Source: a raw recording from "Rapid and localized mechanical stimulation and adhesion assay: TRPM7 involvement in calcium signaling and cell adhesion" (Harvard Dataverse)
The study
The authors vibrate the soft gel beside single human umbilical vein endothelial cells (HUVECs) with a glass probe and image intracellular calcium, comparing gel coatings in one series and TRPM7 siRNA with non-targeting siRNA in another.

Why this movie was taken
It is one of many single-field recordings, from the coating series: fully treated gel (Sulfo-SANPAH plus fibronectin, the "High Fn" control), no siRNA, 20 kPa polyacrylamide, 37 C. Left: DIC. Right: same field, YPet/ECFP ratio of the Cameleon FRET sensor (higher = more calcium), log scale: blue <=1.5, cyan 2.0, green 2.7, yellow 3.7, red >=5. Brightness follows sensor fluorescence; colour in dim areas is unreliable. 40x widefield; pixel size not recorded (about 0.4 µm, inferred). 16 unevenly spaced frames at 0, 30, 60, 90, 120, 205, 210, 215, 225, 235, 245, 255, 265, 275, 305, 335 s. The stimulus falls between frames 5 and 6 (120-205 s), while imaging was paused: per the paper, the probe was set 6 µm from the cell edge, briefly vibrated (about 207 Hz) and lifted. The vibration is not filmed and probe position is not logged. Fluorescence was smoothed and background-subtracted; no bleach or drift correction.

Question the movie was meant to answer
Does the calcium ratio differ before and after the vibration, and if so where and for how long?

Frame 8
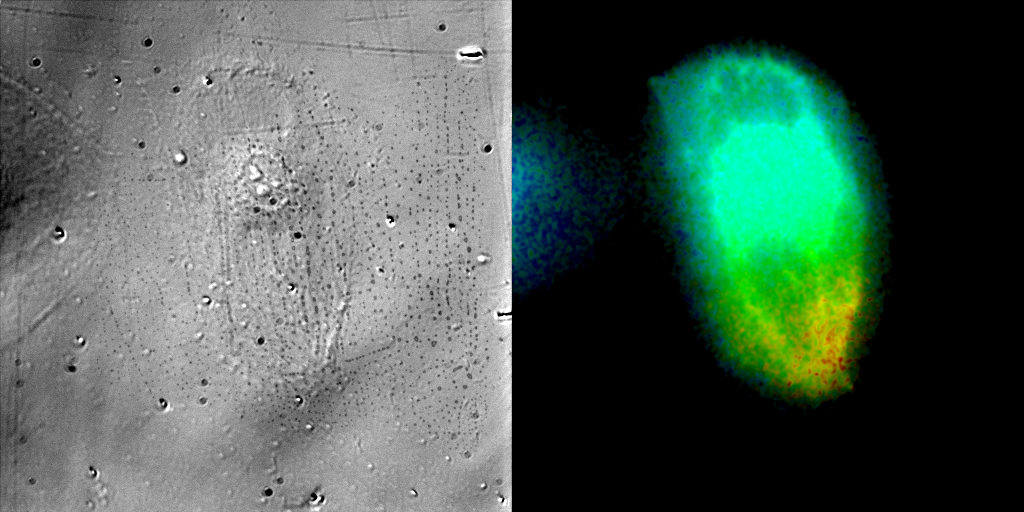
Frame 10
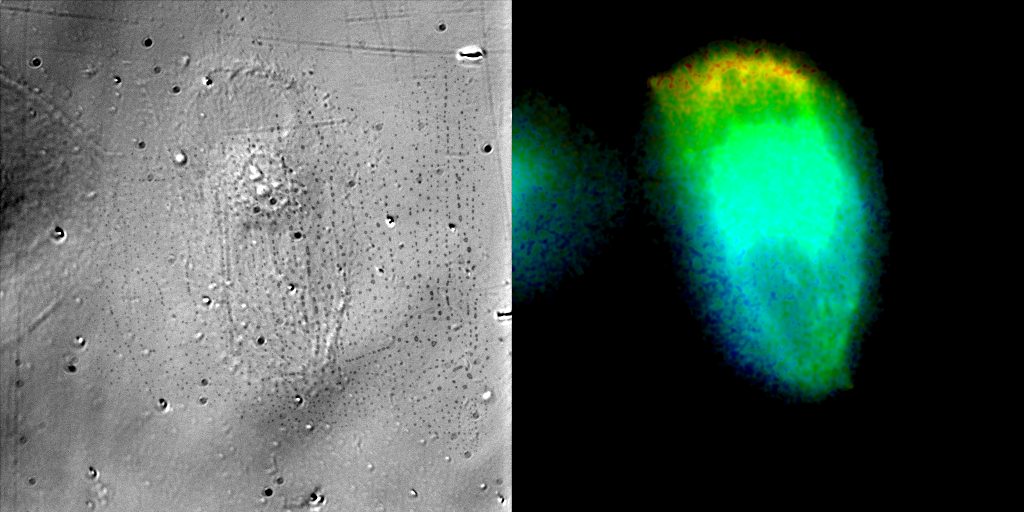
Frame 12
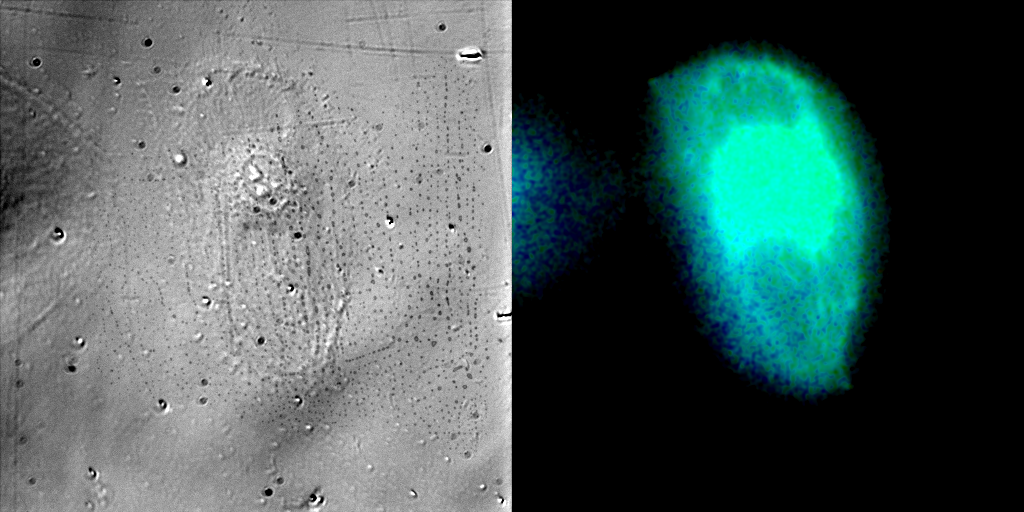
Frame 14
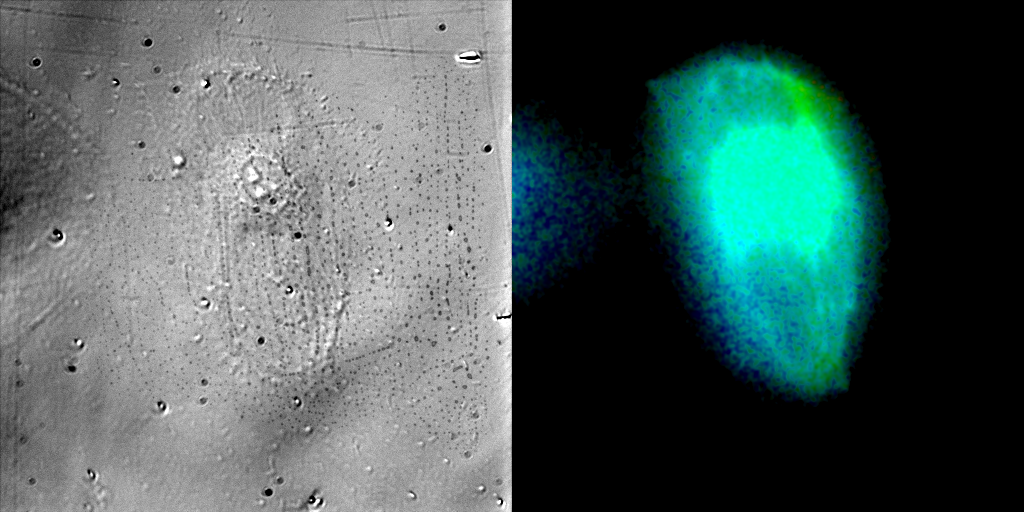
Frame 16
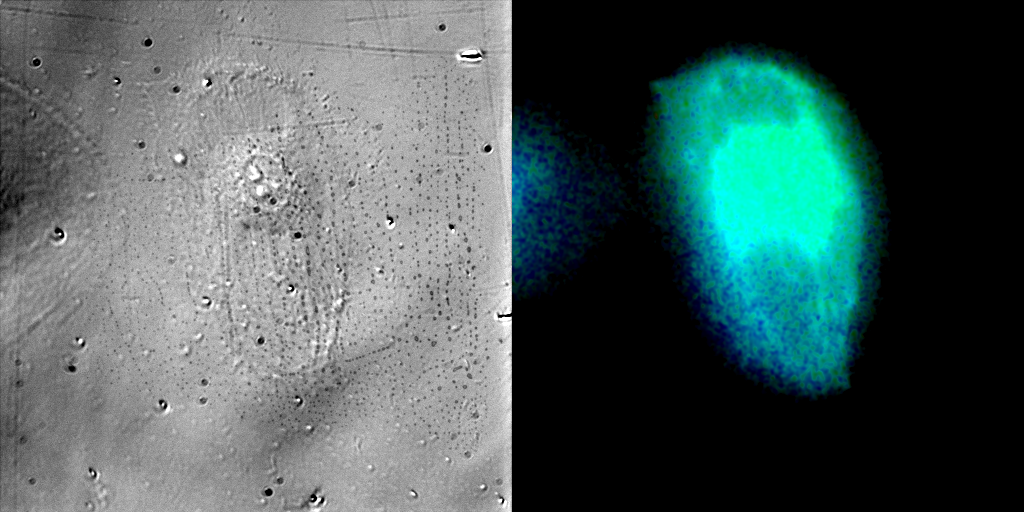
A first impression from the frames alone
Calcium activity appears to travel around the cell's rim and bypass the thick centre. Seen in frames: at 225 s (recording schedule) the rise sits on the neighbour-side shoulder while the rest of that end is near baseline. At 235 s it lies along the rounded end's margin, at 245 s the slowest-clearing remnant is further round on the far side, and at 275 s a fresh patch appears on the far shoulder. The order is consistently one way round, and the centre barely responds. The notes treat the second and third rises as separate. Inference: they may be one slow, interrupted wave in a cortical or thin-lamella excitable layer (peripheral ER or edge channels), with the third patch firing where the second faded. The cell looks quiet at 255-265 s, so two independent puffs ordered by chance are also possible.

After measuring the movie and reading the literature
Second calcium rise at far end, not circling
In this one blood-vessel cell, a second calcium rise spread over the end away from the first rise within about 10 seconds and faded; a weak patch 30-40 seconds later was a re-firing of an area already covered, so no slow wave around the cell's rim is shown.

The rim-wave claim fails its main test: the patch said to complete the circuit had already fired. The tests of mechanism could not be run: there is no faster imaging, drug block or unstimulated control, and one cell carries the whole sequence.

After the probe vibration this HUVEC shows a large calcium rise at its lower end, then a second at the opposite end. The sightings are real. The neighbour-side shoulder reaches 1.63 times baseline at 225 s, the end margin and apex about 1.75 at 235 s, a weak remnant sits near the apex at 245 s, and a far-shoulder patch of 1.24 appears at 275 s. The patch is well beyond baseline nulls.

The exact footprint of that patch had risen to 1.36 at 235 s and was at baseline at 255 and 265 s before rising again, at all four thresholds and under 4 px shifts. It is a re-firing. Between 225 and 235 s the active area does expand one way, by about 120 px of arc, but its trailing edge and, from 235 to 245 s, its peak stay fixed. That is one frame step of an expanding area, not a pulse circling the rim.

Evidence on rim confinement is mixed. The rise starts about 54 px inside the edge. At 235 and 245 s it is strongest near the edge, and weighting by brightness does not remove the gradient, so I cannot blame thickness averaging alone. A fast edge-favouring spread within that one interval remains possible (about 15%). The centre is able to respond: 1.32 in its deep part during the first rise here, and doubled in C2.

Slow rim travel repeats in 0 of 5 other movies. A delayed, separate far-end rise repeats in one, C6, where the far corner goes from 1.01 to 1.85 between 220 and 235 s and the rise then moves inward: 2 of 4 fully coated cells in all. Its cause is untested. C2 fires without a stimulus at 90 s, and the neighbour fires together with the shoulder in C4 but not in C6.

The source paper measures a circle beside the probe and, in the passages read, does not mention a second distant rise. The nearest known result is the group's 2011 paper, PMC3203865, with global responses beyond 50 um that need PLC and ER stores. Only the separate second ignition and re-firing would be new detail.

Verdict: real calcium events, misread as a circuit; an ordinary far-end response followed by a local re-firing is preferred.

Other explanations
1. One slow interrupted rim wave (the first reader's idea): about 4%. For: hot spot order at 225, 235, 245 s; edge-weighted rise. Against: the 275 s site had fired and recovered; two silent frames; static trailing edge and peak; internal start; 0 of 5 repeats.

2. Fast edge-favouring spread at 225-235 s only, then an independent patch: about 15%. For: edge-weighted rise at 235-245 s that brightness weighting does not remove; flanks lead the centre in the first wave (1.40 and 1.54 against 1.19 at y=200, 210 s). Against: internal start at 225 s; both flanks lead, so no one-way preference. One frame step cannot decide.

3. Continuation of the first wave up the left flank: about 5%. For: flank 1.34 at 210 s; the line to the shoulder reads 1.08 at 210 s. Against: at 215 s the line reads 1.05, 1.02 and 1.03, then the shoulder alone jumps to 1.63.

4. Spontaneous firing unrelated to the stimulus: the same two-event shape, cause untested. For: C2 at 90 s; C6's far corner blips at 60 s (1.07-1.08). Against: none of 5 baseline frames of C4 shows it. Not given a separate probability, since it is about cause, not pattern.

5. Noise, drift or colour artefact: about 1%.

Chance order: three places along an arc are monotonic one time in three, so the order itself is weak evidence (inference).

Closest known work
Nearest: PMC3203865 (opened by passage), the same group's earlier HUVEC gel-vibration study with Cameleon. Same: distant rises after local vibration (global in 80% of controls, beyond 50 um from the probe), dependent on entry, PLC and ER stores. Differs: cells are scored in thirds; no separate second ignition or re-firing found in the passages read. What is left as new is only that detail, in 2 of 4 fully coated cells.

PMC4421034 (review, opened by passage): local calcium pulses and flickers at the front of migrating cells. Same: recurrent local rises in a lamella. Differs: no probe stimulus.

PMC3531288 (opened by passage): mechanically triggered waves along HUVEC chains. Differs: between cells, no perimeter analysis.

PMC4422584: source, opened by passage.

A paper on endothelial waves starting at caveolin-rich edges is remembered only; the search did not return it.

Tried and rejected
Tests the rim claim needs, and results:
- Perimeter kymograph and arc edges: one expansion step, then fixed peak; came out against.
- New arrival at 275 s: against, in 4 of 4 thresholds and under 4 px shifts.
- Rim confinement by depth: mixed. Internal at 225 s; edge-weighted at 235-245 s.
- Optical averaging as the whole cause of the gradient: my own earlier account, not supported, as the brightness-weighted excess is not flat.
- Repeat in other cells: 0 of 5. C5 and C6 masks merge neighbours, so point regions were used.
- Not possible here: faster or confocal imaging, IP3-receptor block, calcium-free medium, unfilmed probe position, raw channels.
- Could the processing have produced it? Smoothing of 1.5 px is far below the patch size; the colour scale was not saturated at these sites (decoded ratios below 5); 10 s sampling could turn staggered local onsets into apparent travel, so that limit stands. Widefield projection mixes thick and thin parts and may contribute to the pale centre.
- Literature searches match titles and abstracts only; no circumferential calcium wave in an endothelial cell was found.

